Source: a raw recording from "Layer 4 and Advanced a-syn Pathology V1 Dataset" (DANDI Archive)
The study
Alpha-synuclein preformed fibrils, which seed Lewy-like aggregates, were injected into mouse primary visual cortex (V1), and neuronal calcium was imaged there in living mice, in layer 4 at 3-6 months after injection and in another line at a later stage.

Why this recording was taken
It is one of many runs collected to follow activity over time; nobody chose it for what it shows. It is a spontaneous activity run in live Scnn1a-Cre:GCaMP8s mouse 1160, 5 months after injection; the file does not say whether the mouse got fibrils or was a control. Two-photon imaging; GCaMP8s, mainly in layer 4 excitatory neurons, brightens when they fire and does not label aggregates. Left: fluorescence, fixed contrast. Right: same field, dF/F against each pixel's 30th percentile in this clip, 0% black to +74% white; fine speckle is noise, embossed edges are tissue motion. The clip is the last fifth of the run (raw frames 2394-2993 of 3000, 10 Hz), 4 averaged per frame, so 0.4 s apart, 0 to 59.6 s. Averaging blurs fast events. Frames were rigidly aligned and smoothed; bleaching was not corrected. No scale; the view may be rotated or mirrored.

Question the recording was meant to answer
Which cells, if any, change in calcium signal during the run, when, and are the changes separate or shared?

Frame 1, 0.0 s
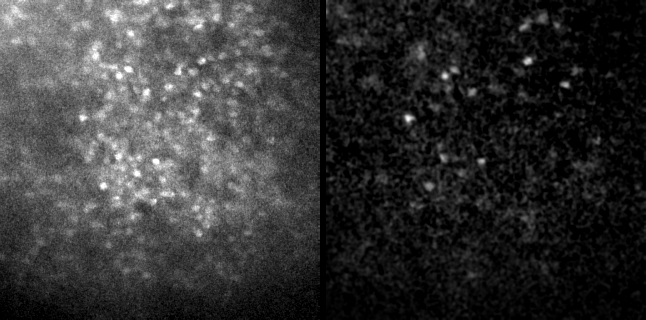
These are excitatory neurons of mouse primary visual cortex, mainly in layer 4, where axons from the visual thalamus deliver input and neighbouring cells excite one another while local inhibition, unlabelled here, keeps firing sparse. When a neuron fires, calcium enters through voltage-gated channels and binds GCaMP8s, so its cell body brightens, then fades as calcium is pumped out. During spontaneous activity, thalamic drive, recurrent input and behavioural state such as arousal or movement can recruit cells singly or together. Elsewhere, alpha-synuclein aggregates have been linked to altered synapses and excitability, but this mouse's treatment is not stated and the sensor does not show aggregates, so nothing here can be assigned to pathology. The run asks which cells change, when, and whether they do so together.

At the start, the network is sparsely active: roughly a dozen scattered cell bodies stand above their own baselines, the strongest at the flank of the labelled population and in its upper part, while most neurons sit near baseline. Many cells that look bright in raw fluorescence show little dF/F, so their brightness probably reflects sensor expression or resting calcium. The elevated cells share this moment, but one averaged frame cannot show whether they began firing together or are decaying from separate earlier events.

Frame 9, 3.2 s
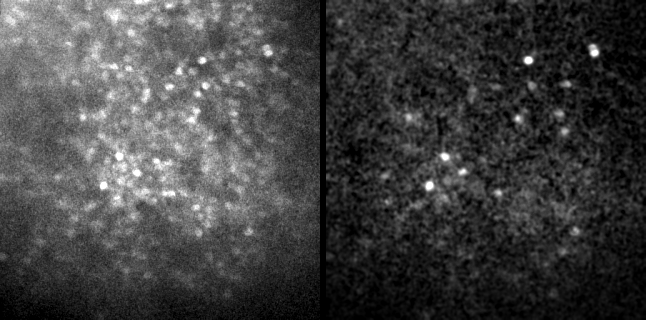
The network swaps its active members, first one cell at a time and then partly together. The flank neuron that led at the start loses about 40% of its signal by 1.6 s, as expected when firing slows and calcium is cleared, but then holds a plateau until 3.2 s, so it has probably not fallen silent. Meanwhile a neuron in the lower cluster climbs stepwise from 0.4 s and stays high, so it is probably firing repeatedly; a cell farther out flares to become the strongest at 0.8 s and fades by about 3 s.

Between 2.0 and 2.8 s, recruitment becomes shared: two neighbours in that cluster brighten strongly, an upper neuron that had been fading rebounds, and an adjacent pair near the upper flank, silent until 2.0 s, becomes among the strongest. Because these cells are far apart, common thalamic or arousal-related drive is plausible, with local excitation perhaps helping within the cluster. Most neurons still do not join. The faint field-wide rise in dF/F could be neuropil activity, but slight tissue motion could also produce it.

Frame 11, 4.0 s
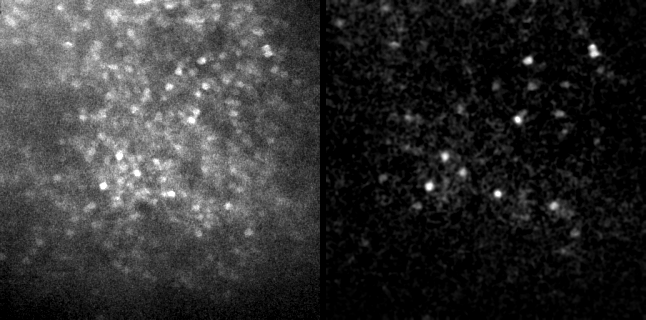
The shared episode breaks up into staggered activity, with some neurons recruited while others wind down. Beside the lower cluster, a neuron already rising at 3.2 s becomes strong by 3.6 s and holds. Another, farther along the same side, appears at 3.6 s and is already weakening by 4.0 s, consistent with a brief burst. A mid-field neuron stays moderate until 3.6 s, then climbs sharply, so it probably fires again.

Of the cells recruited earlier, the upper neuron and two cluster members dim by 4.0 s, one of them after a small peak at 3.6 s, while the lowest cluster cell and the upper flank pair remain high. Slow calcium clearance or continued spiking could sustain them.

The diffuse field-wide signal drops by 3.6 s as these new cells rise, so their brightening is not a general shift in brightness. The drop fits either waning neuropil input or tissue returning to focus depth. Staggered onsets suggest shared drive filtered by each cell's own inputs, or sequential local excitation.

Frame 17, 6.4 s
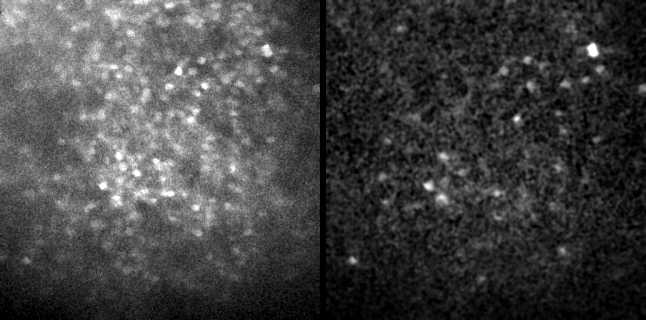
The earlier group winds down and other neurons take over, so activity moves between cells rather than ending. From 4.0 to 5.6 s the mid-field neuron and most lower-cluster members fade gradually, as expected when firing tapers and accumulated calcium is cleared.

At 5.2 s a neuron below the upper flank pair brightens abruptly, while another appears in the upper field and peaks at 5.6 s. Both then fade, consistent with brief bursts. A cell beyond the lower edge, faint at 4.8 s, follows a similar course. The flank pair, which had dimmed by 4.8 s, climbs again to become strongest at 6.4 s; this rebound points to renewed firing rather than slow clearance.

By 6.4 s a lower-cluster neuron and a distant outlying cell have also risen. The field-wide signal increases from 6.0 s, so weak rises are ambiguous: common neuropil input or a focus shift could contribute. The strongest local increases stand well above it, probably reflecting separate recruitment, perhaps on a shared drive.

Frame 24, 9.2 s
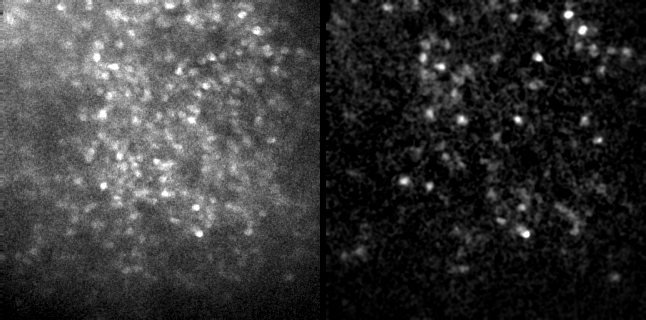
The population moves from a diffuse activation into a wider, staggered recruitment of single neurons. At 6.8 s a neuron on the flank opposite the upper pair brightens abruptly, as expected from a burst, while that pair fades by 7.2 s. The field-wide signal swells to almost a fifth above its usual level from 6.8 to 8.0 s, so shared neuropil input may accompany these events.

A lower neuron rises at 7.2 s and holds until 8.8 s. By 8.0 s two neurons beyond the upper pair are active and remain strong, while a lower-cluster cell rebounds, then weakens by 9.2 s. The mid-field neuron climbs again at 8.8 s, an upper neuron strengthens through 9.2 s, and another near the lower edge peaks then.

More cells switch on between 8.0 and 8.8 s than independent timing would give, so part of this recruitment is truly clustered. Arousal-related drive reaching cells with different thresholds is one possibility. But cells blur at 7.6 s, and from 7.2 s several bodies fall below their own usual brightness without sideways displacement, which points to tissue moving through the focal plane; that movement could create some of the apparent recruitment. By 9.2 s the diffuse signal has collapsed while these cells stand out, so a general rise cannot explain them.

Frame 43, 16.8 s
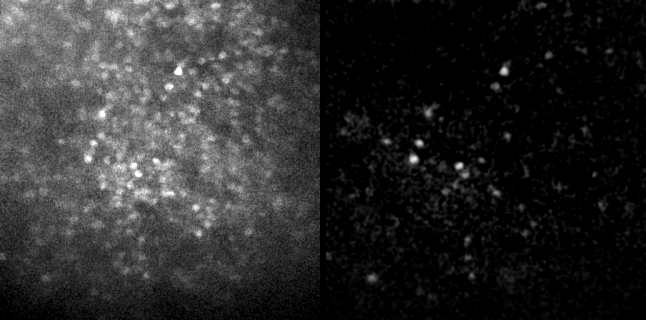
The staggered recruitment subsides, and activity then concentrates in a few separate neurons. By 10.4 s most earlier active cells have dimmed along with the diffuse signal, fitting reduced firing and calcium clearance, although a focus shift could deepen the drop.

At 11.6 s two neurons in a compact group of the lower middle population are bright. At 12.0 s the flank neuron seen at 6.8 s rebounds and a row of cells at the opposite upper flank appears, all in one sample and with a peak of diffuse signal; an adjacent cell in the compact group climbs to become strongest by 12.4 s. Common input is plausible. However, the tissue also moves in depth here: between 12.0 and 13.2 s many labelled bodies, especially in the upper field, sink below their own usual brightness, so some of the row may have come into focus rather than begun to fire.

The diffuse signal is already low again by 12.4 s and falls below its usual level at 14.0 s, yet the flank neuron and the strongest group member stay high until 14.4 s or later, so sustained or repeated spiking is likely. An upper neuron rises by 15.6 s and holds, partly perhaps as focus recovers; by 16.8 s a neighbour and two other flank neurons have joined while the earlier leaders weaken. These offset time courses show a changing set of active cells, not one shared event.

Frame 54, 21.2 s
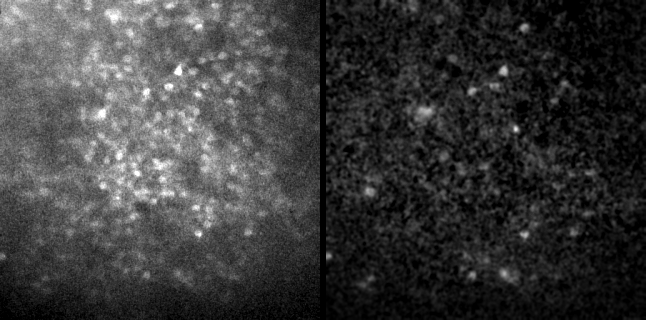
The earlier active group winds down, a few separate neurons stay active or join, and a different set rises at the end. The flank neurons and lower middle group fade from 16.8 to 19.2 s, as expected when firing tapers and calcium is cleared. Their sharpest dimming, by 17.2 s, coincides with a field-wide drop, so waning neuropil input or a focus shift may exaggerate it.

The upper neuron rebounds from 18.0 s and stays high through 19.6 s, so it probably fires again. A neuron nearer the top appears with it, and another near the lower edge stands out at 18.4 s. The lower one weakens by 19.2 s, then partly recovers, while the background stays low at 19.2 s, supporting cell-specific activity.

Diffuse signal rises unevenly from 19.6 s. By 21.2 s a compact mid-field neuron, an outlying cell, and a broad patch at the near flank brighten, possibly recruited by common input. The patch lies on the flank neuron that fired strongly from 12.0 to 14.4 s, so that cell may be active again, but its spread also allows surrounding neuropil or tissue motion.

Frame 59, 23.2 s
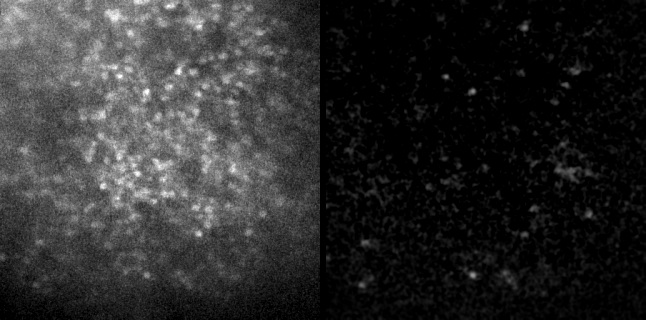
The network falls quiet after one more brief round of firing by separate neurons. The compact mid-field cell loses about 40% of its signal by 21.6 s, then stays weakly active until 22.4 s, consistent with a short burst followed by slower decline, and the near-flank patch fades gradually through 22.8 s. That smooth decay makes a momentary motion artefact less likely for the patch and fits calcium clearing from a cell and perhaps its surrounding processes.

At 22.0 s a lower-edge neuron, already active, jumps to its peak, probably through renewed spiking. A small upper neuron and one at the opposite lower flank also brighten then, but are strongest at 22.4 s. These cells are far apart, so shared input is possible, though most neurons do not join.

From 22.4 s the diffuse signal drops steeply, and by 23.2 s few cells stand out. Waning network drive fits, but a focus shift could deepen the drop. A weak patch emerging at the opposite flank from 22.8 s may be local neuropil activity or uneven tissue motion.

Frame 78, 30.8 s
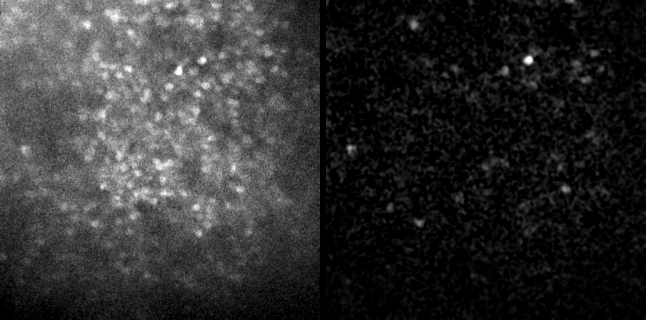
The network stays sparse, and a few neurons take turns firing against a rising and falling background. At 23.6 s the small upper neuron and a distant outlying cell flare again; the upper neuron's touching partner jumps one sample later, at 24.0 s, so the pair is recruited in sequence, though 0.4 s averaging cannot show the true delay. The first neuron stays strong through 26.0 s although the diffuse signal has almost vanished, so its activity is cell-specific, and it outlasts known sensor decay enough to suggest continued spiking. The partner loses half its signal by 24.8 s, then lingers weakly; as the first declines the two become about equal at 27.2 s, and both are near baseline by 28.4 s. Shared input or excitation from one to the other could link them.

Near that low point, a neuron toward the upper edge and several flank cells stand out. The outlying cell, almost silent by then, rises again from 28.8 s and peaks at 29.2 s, probably from a new burst. At 30.4 s an upper neuron, inconspicuous just before, brightens abruptly and by 30.8 s is the strongest of the moment while most neighbours stay quiet.

The weak flank patch noted earlier fades by 25.6 s and partly returns with the field-wide rise at 27.2 s, favouring neuropil or tissue motion over a single cell.

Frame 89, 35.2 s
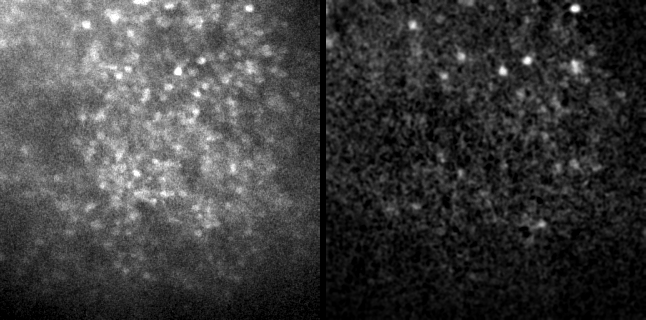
The network passes through a quiet trough and then recruits neurons again, mostly in its upper part. The upper neuron that led at 30.8 s, the leader, fades by 32.4 s as its calcium clears, while the outlying cell also declines. A close neighbour of the leader, which joined at 31.2 s, stays moderately active although the diffuse signal nearly vanishes, so its activity is cell-specific.

Diffuse signal returns from 32.8 s, when another upper cell, already active, brightens. By 33.6 s the leader rebounds, probably through new spiking, and two flank neurons flare together, losing about half their signal by 34.4 s, consistent with brief bursts. A compact upper-flank group then strengthens as that background eases. Between 34.0 and 34.8 s a neuron at the top edge climbs from faint to strongest, and by 35.2 s the leader and its neighbour are both high.

Shared drive with different thresholds could explain these staggered onsets, though a focus shift may add to the general rise. At 35.2 s a small bright body appears near the lower edge beside a dark spot; new firing or tissue motion could produce it.

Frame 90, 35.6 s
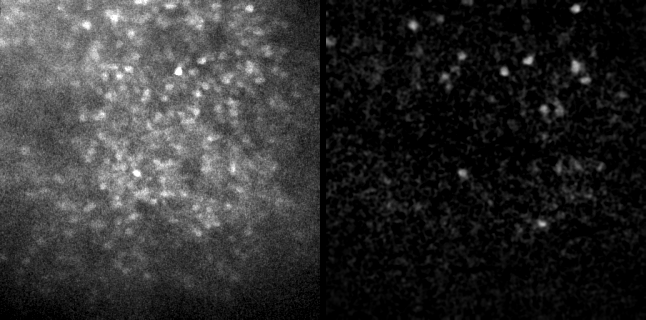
The network's shared background falls away while individual neurons stay active and a few more join, so this is cell-specific firing rather than a general rise. Diffuse signal drops sharply in 0.4 s, yet the upper leader, its neighbour and the top-edge neuron remain well above it, though dimmer. Lingering calcium or continued spiking could hold them up; part of their dimming probably belongs to the field-wide drop, whether that is waning neuropil input or a focus shift.

Against this falling background, a lower-cluster neuron, weak at 35.2 s, becomes clearly bright in both dF/F and raw fluorescence, as expected from a new burst. A neuron below the upper flank group and another beside that group also emerge. Their separation from the lower-cluster cell makes local excitation alone an unlikely link; common drive or coincidence could explain the timing.

The lower-edge spot persists as a compact body, so firing is plausible there, although motion remains possible.

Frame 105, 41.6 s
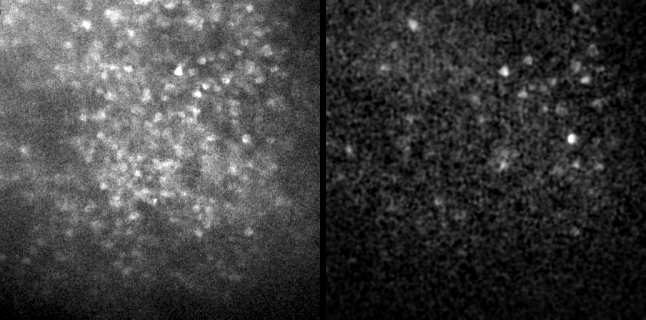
The network hands activity from the upper neurons to a new set, and one flank neuron ends as the strongest. From 36.0 to 36.4 s the leader's neighbour, a member of the upper-flank group and a small pair on the opposite side brighten while the diffuse signal is still low; the leader follows at 36.8 s as that signal rises. Their early onset makes a general rise an unlikely cause, though shared drive remains plausible. The leader and its neighbour stay well above background when that signal collapses at 38.0 s, then nearly fade by 39.6 s, as expected when spiking stops and calcium is cleared.

Two touching cells nearby brighten together at 38.8 s and peak by 39.2 s; they still stand out at 39.6 s, although the background has gone, so their rise is cell-specific. A lower mid-field cell also peaks at 39.2 s, but spreads into a hazy patch by 41.6 s, perhaps from neuropil or a focus shift. The flank neuron jumps at 40.4 s, dips, then climbs to brightest at 41.6 s, also in raw fluorescence, suggesting repeated firing. The leader's neighbour rebounds from 40.8 s, probably with new spikes, while the leader itself stays weak.

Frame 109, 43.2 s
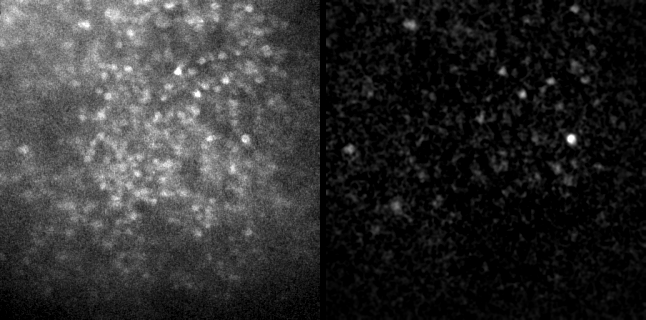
The network falls back toward quiet after one more brief recruitment, while the flank neuron keeps its high calcium. At 42.0 s a neuron close to the upper leader and its neighbour jumps from faint to strong, also in raw fluorescence, and two smaller cells between it and the flank brighten with it. The jump fits a short burst: the neuron stays high at 42.4 s, then fades by 43.2 s. One of the small cells is lost by 42.4 s while the other persists. Their shared onset and closeness make local excitation or common input plausible.

The leader's neighbour, already high, declines steadily, as expected when spiking tapers and calcium is cleared. Diffuse signal drops from 42.4 s and nearly vanishes, from waning neuropil input or a focus shift, and the hazy mid-field patch goes with it. The flank neuron barely dims through this drop, so it is probably still firing. A weaker outlying cell and a patch at the lower flank also outlast the background.

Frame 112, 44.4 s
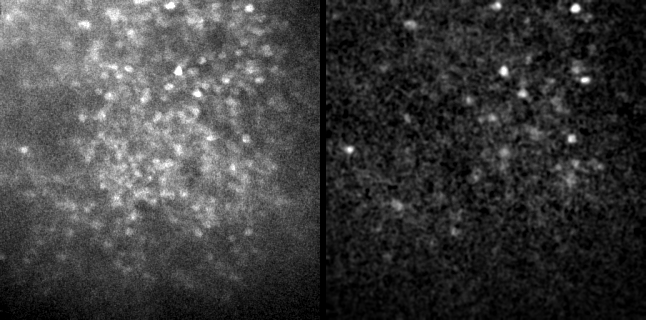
The network leaves its brief quiet and recruits separate neurons again, while the long-active flank neuron finally winds down. That neuron dims steadily from 43.2 s even as the diffuse signal rises, so its firing has probably tapered and its calcium is being cleared.

The new onsets are staggered. An upper-flank neuron strengthens at 43.6 s, becomes bright by 44.0 s and holds. The outlying cell, only moderate at first, also jumps at 44.0 s. An upper neuron and two cells near the top edge begin rising then and are strongest at 44.4 s, with matching gains in raw fluorescence. These compact rises far exceed the background and fit new bursts.

Because the cells are widely spaced and diffuse signal returns from 43.6 s, shared thalamic or arousal-related drive reaching cells with different thresholds is plausible. A focus shift could contribute to the general rise and to the faint mid-field patches, but not readily to the flank neuron's opposite course.

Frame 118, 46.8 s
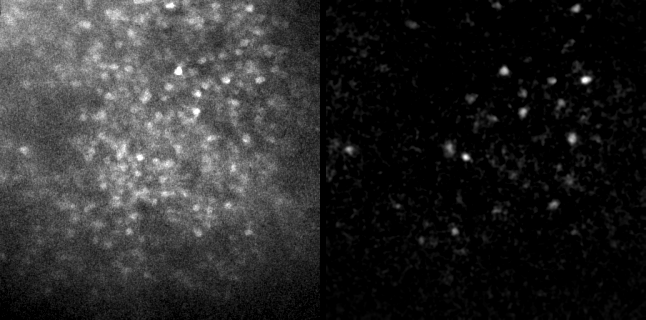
The network passes activity from the neurons recruited at 44.4 s to a new, staggered set, then loses its shared background. A lower-edge neuron leads, jumping from faint to strong at 44.8 s and fading after 46.0 s, consistent with a brief burst. At 45.6 s a mid-field neuron brightens abruptly and two upper neurons climb, peaking at 46.0 s with matching raw gains. One upper neuron wanes by 46.4 s, while the mid-field cell holds longer, so it probably keeps firing. A patch beside it emerges at 46.4 s, perhaps a neighbour recruited by local excitation or common input. Meanwhile the upper neuron beside the earlier leader and the top-edge cell decline as calcium clears.

Diffuse signal nearly vanishes within 0.4 s at 46.8 s, from waning neuropil input or a focus shift, and most active cells dim with it. An upper-flank neuron instead rebounds, and a lower-flank cell that appeared at 46.4 s stays visible, also in raw fluorescence; both probably fire anew, independently of the general signal.

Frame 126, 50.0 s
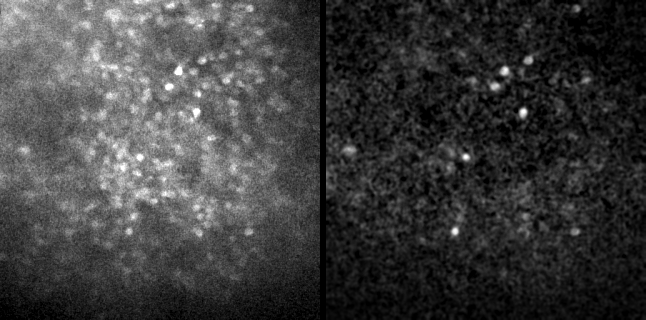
The network settles into a quiet trough, then a few neurons fire again as the shared background returns. Apart from a brief return at 47.6 s, the diffuse signal stays at or below its usual level through 48.4 s and most active cells dim. The lower-flank cell is almost gone by 47.2 s, so its burst was brief, and the patch beside the mid-field neuron fades by 48.4 s. The upper-flank neuron outlasts them, then weakens from 48.8 s even as the background rises, as expected when its spiking tapers and calcium is cleared.

The mid-field neuron stays about 40% above its surroundings through the depth of the trough, so it probably keeps firing on its own input. Diffuse signal then returns, first in the lower field, which fits either regional neuropil activity or an uneven focus shift. The lower-edge neuron strengthens at 48.8 s. By 49.6 s two upper neurons climb, and at 50.0 s a close neighbour jumps, with raw gains. These compact rises exceed the background, suggesting separate bursts, perhaps on shared drive.

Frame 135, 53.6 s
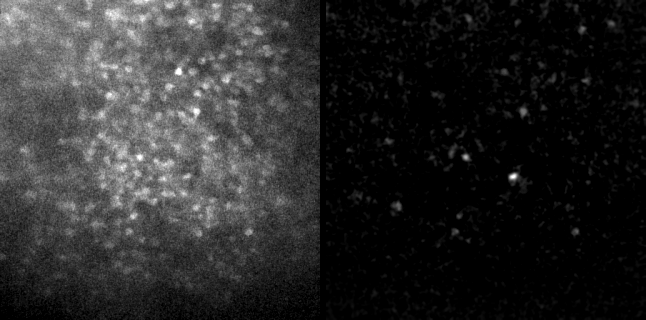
The network winds down its upper group, and single neurons elsewhere then fire in turn as the shared background rises and collapses. The upper neuron that led at 50.0 s drops sharply by 50.4 s, consistent with a short burst, while the nearby pair holds until then and fades unequally by 52.0 s. The lower-edge neuron stays strong at 50.4 s as a close neighbour briefly joins, so local excitation or common input could link them. A cell at the lower flank, faint at 50.4 s, is bright by 51.2 s and then declines.

The mid-field neuron stays high through 52.4 s, suggesting repeated spiking, then dims. A cell beside the lower middle population emerges at 52.4 s, peaks among the sampled moments at 52.8 s, and remains strongest at 53.6 s although diffuse signal has almost vanished. Its activity is therefore cell-specific. Waning neuropil input or a focus shift probably deepens the dimming elsewhere.

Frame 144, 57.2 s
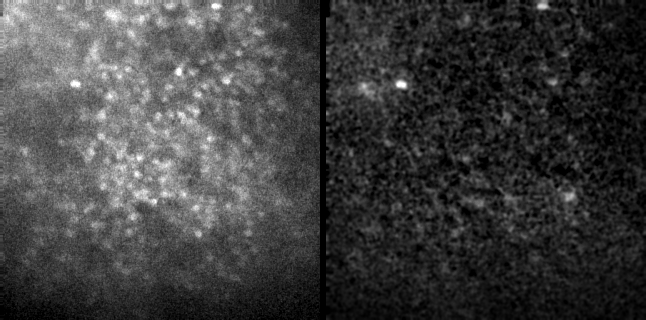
The network hands activity from a mid-population neuron back to the long-active mid-field neuron, then to single cells at the edges of the labelled population. By 54.4 s the previous leader dims even as the diffuse signal returns, so its firing has probably tapered. The mid-field neuron, active since 45.6 s and moderate at 53.6 s, rebounds to become strongest at 54.4 s and stands out at 55.2 s after the background drops, so its signal is cell-specific; it then fades through 56.4 s as calcium clears. Its return shows the same cell being driven repeatedly rather than a new one joining. An upper neuron also brightens at 54.4 s but soon weakens, consistent with a shorter burst.

A top-edge neuron is strong by 56.0 s and stays high through 57.2 s, suggesting repeated spiking. As the background rises again, an outlying flank neuron, faint at 56.8 s, flares abruptly by 57.2 s, also in raw fluorescence, as expected from a new burst. Its doubled outline points to tissue motion during averaging, which probably distorts its shape rather than creating the flare. The hazy patch beside it could be neuropil activity, a neighbour recruited by shared input, or uneven motion.

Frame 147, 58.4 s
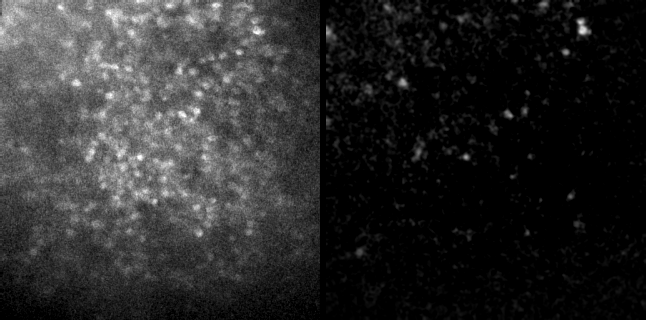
The network hands activity to an upper-flank pair as its shared background collapses. The outlying flank neuron fades from its 57.2 s flare but is still visible at 58.4 s, as expected when a burst ends and calcium is cleared. Its outline is single again by 57.6 s, supporting motion as the cause of the doubling.

The top-edge neuron stays strong at 57.6 s, then drops sharply by 58.0 s. A second lower-flank cell and a distant lower outlying cell appear at 57.6 s and weaken afterward. At 58.0 s two touching upper-flank cells jump from near background to strongest, also brightening in raw fluorescence, while the mid-field neuron that was strongest at 54.4 s rises once more, probably with new spikes.

Diffuse signal falls steeply from 57.6 s and lingers longest around the outlying neuron, fitting regional neuropil activity or an uneven focus shift. One cell of the touching pair climbs further through this drop while the other already fades, so their firing is probably cell-specific and not tightly locked; common input or mutual excitation could still link their shared onset.

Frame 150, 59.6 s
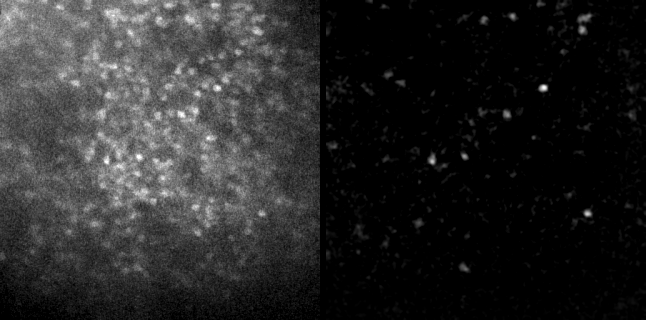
The network ends the clip with one more brief, partly shared recruitment, and its cell-specific activity outlasts the collapse of the shared background. The upper-flank pair dims by 59.2 s but stays visible, consistent with calcium clearance. The mid-field neuron climbs again through 59.2 s, probably from new spikes.

As diffuse signal rises at 59.2 s, a neuron near it, a lower-flank cell and a lower-edge cell appear within one sample, and a cell in the upper half, which had fired at 38.8 s, begins to rise. Shared drive is plausible, but some labelled bodies sink below their usual brightness at the same time, so tissue moving through focus could add to these rises. By 59.6 s that background has almost vanished, yet the upper cell climbs to strongest, also in raw fluorescence, and the lower-flank cell stays bright, so a general rise does not explain them.

Across the clip, individual neurons mostly fire in separate, staggered episodes. Onsets cluster beyond chance only around 6.8 to 8.8 s and at 12.0 s, when the tissue was also moving in depth, so neural and motion components of that clustering cannot be separated here.

